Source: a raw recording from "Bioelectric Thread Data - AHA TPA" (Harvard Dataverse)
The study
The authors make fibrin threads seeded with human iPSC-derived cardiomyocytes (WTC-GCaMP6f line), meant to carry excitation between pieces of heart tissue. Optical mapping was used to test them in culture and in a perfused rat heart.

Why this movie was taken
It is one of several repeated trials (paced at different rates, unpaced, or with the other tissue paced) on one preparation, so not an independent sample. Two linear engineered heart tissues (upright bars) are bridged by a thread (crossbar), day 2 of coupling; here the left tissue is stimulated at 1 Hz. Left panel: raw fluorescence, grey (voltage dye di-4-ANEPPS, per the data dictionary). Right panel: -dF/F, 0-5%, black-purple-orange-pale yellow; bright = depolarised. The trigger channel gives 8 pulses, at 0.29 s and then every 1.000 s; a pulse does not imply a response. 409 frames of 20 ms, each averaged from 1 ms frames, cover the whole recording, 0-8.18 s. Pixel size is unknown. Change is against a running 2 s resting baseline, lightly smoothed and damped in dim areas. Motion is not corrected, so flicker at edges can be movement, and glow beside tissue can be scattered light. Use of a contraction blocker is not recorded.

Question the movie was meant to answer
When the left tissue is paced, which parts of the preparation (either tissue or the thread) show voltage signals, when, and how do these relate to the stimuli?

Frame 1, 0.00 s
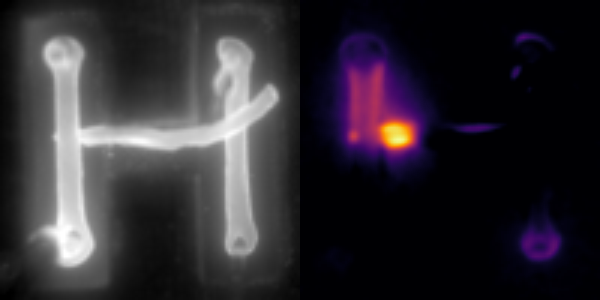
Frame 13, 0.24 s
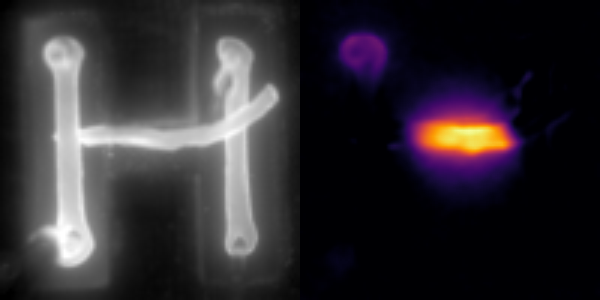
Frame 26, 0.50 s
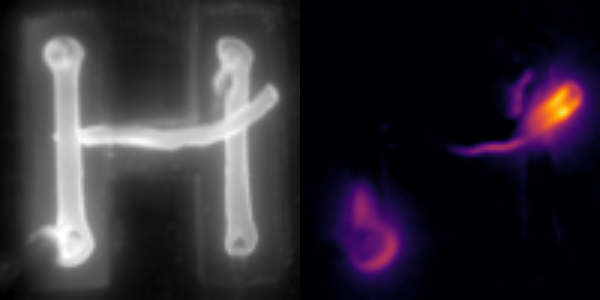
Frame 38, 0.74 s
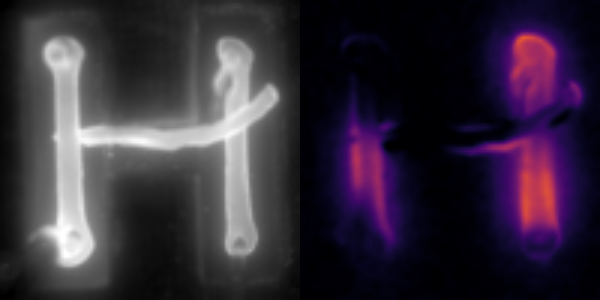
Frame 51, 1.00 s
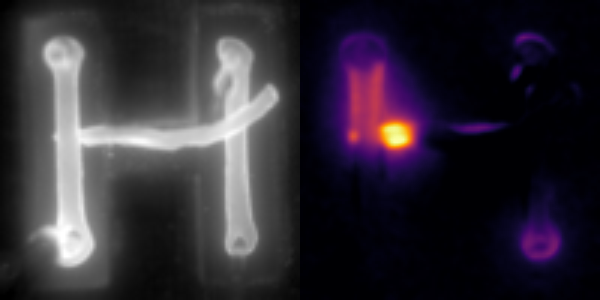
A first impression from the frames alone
The thread fires about 0.2 s after the wave passes beneath it, although a large tissue is feeding a thin strand. Seen: the left-tissue front reaches the thread's level at about 0.66-0.70 s, but the thread's left end fires strongly only at about 0.92 s, first at the strip's gap-facing side; this repeats every beat. Known: a large source driving a small load should transfer easily, so source-sink mismatch predicts the opposite. Inference: current is limited at the interface by few gap junctions, a fibrin layer or poorly excitable thread cells. The strip stays depolarised at this level for most of the wait, so success may depend on its action potential outlasting the delay, and shorter action potentials at faster rates would then cause block.

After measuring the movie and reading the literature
Tissue-to-thread hand-off is slow and interval-dependent
In one lab-grown preparation, the electrical wave in a heart strip waits about a fifth of a second before the cell-seeded thread crossing it fires; the wait was shorter after long rests, and in one faster recording, at the thread's other contact, it lengthened beat by beat until one beat failed to cross.

First, what could not be tested: the cause. No section, stain, drug or stepped-rate trial at one contact is available, and everything comes from one preparation.

Two engineered heart strips are bridged by a thread of cardiomyocytes that appears to pass under the left strip. Paced at 1 Hz, the left strip's wave climbs past the crossing and the thread ignites only later. The first reader's timing is right: 0.204-0.216 s in 8 of 8 beats. Raw pixels and a second timing rule agree, so display processing did not make it. Because the actual contact is hidden, the safe range is 0.11 s (from the strip's upper edge) to 0.28 s (from its lower edge). The strip's wave does not slow at the crossing.

Other trials add what one movie could not show. At the same contact the delay is 0.196-0.214 s in 8 of 8 beats of a 1 Hz repeat, 0.171-0.177 s in 2 of 2 unpaced beats about 1.05 s after the last, and 0.075-0.102 s in 7 of 7 usable beats after 2.6-3.8 s; one end-of-record beat that would disagree could not be measured in raw data. At the opposite contact, with the other tissue paced, the delay is only about 0.07 s at 1 Hz (8 of 8), so a 0.2 s wait is not general. At 1.5 Hz there, 11 of 12 strip waves cross: the delay grows from 0.128 to 0.172 s, one wave passes without igniting the thread, and the next crosses in 0.066 s. Before the block the delay rises steadily while strip transit shows no trend.

Seen: a step delay at the contact, interval-dependent at one contact, and one Wenckebach-type dropout at the other. Inferred: a junction with low safety factor. Against a pure junction account, the strip also slows somewhat with rate and its signal dips slightly into the blocked beat; a hidden slow path could supply up to about half of the 1 Hz delay; stretch or field coupling is not excluded. The reader's idea that the strip's action potential must outlast the delay fits the one block (0.18 s against 0.228 s) but is not tested. 'Source-sink predicts the opposite' is too simple for this geometry.

No paper was found; the record reports only successful propagation. The nearest known work is delayed, 2:1 transmission at fresh engineered contacts (PMC12787915), with Wenckebach-like delay noted in grafted mini-tissues (PMC12477673) and step-delay Wenckebach in the AV node (PMC10154624). What is left as new is a voltage-mapped case at tissue-thread joints. If it held in more preparations, joints rather than thread could limit the rate such bridges carry.

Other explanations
1. Slow hidden path or late contact at the upper edge: can account for about 0.1 s at 1 Hz. Unpaced long-interval beats, where the thread fires together with the strip 8 px above (4.296 and 4.296 s), fit this. It does not give the extra 0.1 s near 1 Hz or the dropped beat unless that path is rate-dependent. About 15% as the whole cause; likely as a contributor.
2. Stretch or field coupling without gap junctions: not excluded, blocker use unrecorded; PMC12477673 models field coupling. About 12%.
3. Weakening of the driving strip rather than the junction: strip amplitude dips and transit is slower at 1.5 Hz, but the strip wave still passes the crossing in the blocked beat. About 4%, more as a contributor.
4. Thread as an entrained pacemaker: silent for seconds unpaced and silent from the block until the next strip wave, about 3%; it does lead the strip in at least one unpaced beat (033, 2.95 s).
5. Optical or processing artefact for the timing: about 1%.
The reader's 'source-sink predicts the opposite' is too simple: the strip drives the thread along its length, in two directions, through an unknown contact area.

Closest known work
Nearest overall: PMC12787915 (opened, passages read): single cardiomyocytes on nanofibres placed on a monolayer; about 3 h later a significant transmission delay and every second wave transmitted, attributed to too few contacts. Same: fresh engineered contact, long delay, partial block. Differs: single cells, hours, no interval dependence or progressive lengthening in the passages read.
PMC12477673 (opened, passages read): hiPSC-CM mini-tissues in rabbit heart; delay 89 +/- 50 ms, 2:1 to 4:1, 'Wenckebach-like' progressive delay in at least one preparation; gap junctions argued against. Differs: acute graft-host, calcium signal.
PMC10154624 (opened, passages read): rabbit AV node; atrium-AVN step delay growing 26 to 89 ms to Wenckebach block, same dye. Differs: native tissue.
PMC6004416 (opened, passages read): hPS-CM on fibrin microthreads, 3.7-24 cm/s; no coupling to another tissue in the passages read.
PMC4498815 (opened, passages read): patches uncoupled, injected grafts coupled; no junction delay in passages read.
PMC9007348 (not opened): model of patch-host interaction.
Left as new: voltage-mapped delay at a tissue-to-thread contact in one bridge, its dependence on interval, and one progressive dropout.

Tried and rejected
Thread prepotential during the wait: unreadable, since off-thread pixels show a similar foot and the ramp in 035 coincides with motion-like bright/dark edge pairs. Slowing of the strip by the thread: not seen. Delay made by smoothing or normalisation: rejected on raw pixels with two timing rules. Rate-related prolongation of the strip's action potential in 058: contaminated by thread light. One 033 beat at 16.3 s (0.089 s after 1.74 s) would contradict interval dependence, but it lies at the recording's end and is not recovered in the raw panel, so I left it out; treat it as a possible counterexample. Thread-to-strip delays look like roughly 0.1-0.2 s at both contacts, but the crossing hides the first activated strip tissue, so direction dependence is open. The folded 1.5 Hz map is invalid because beats differ.

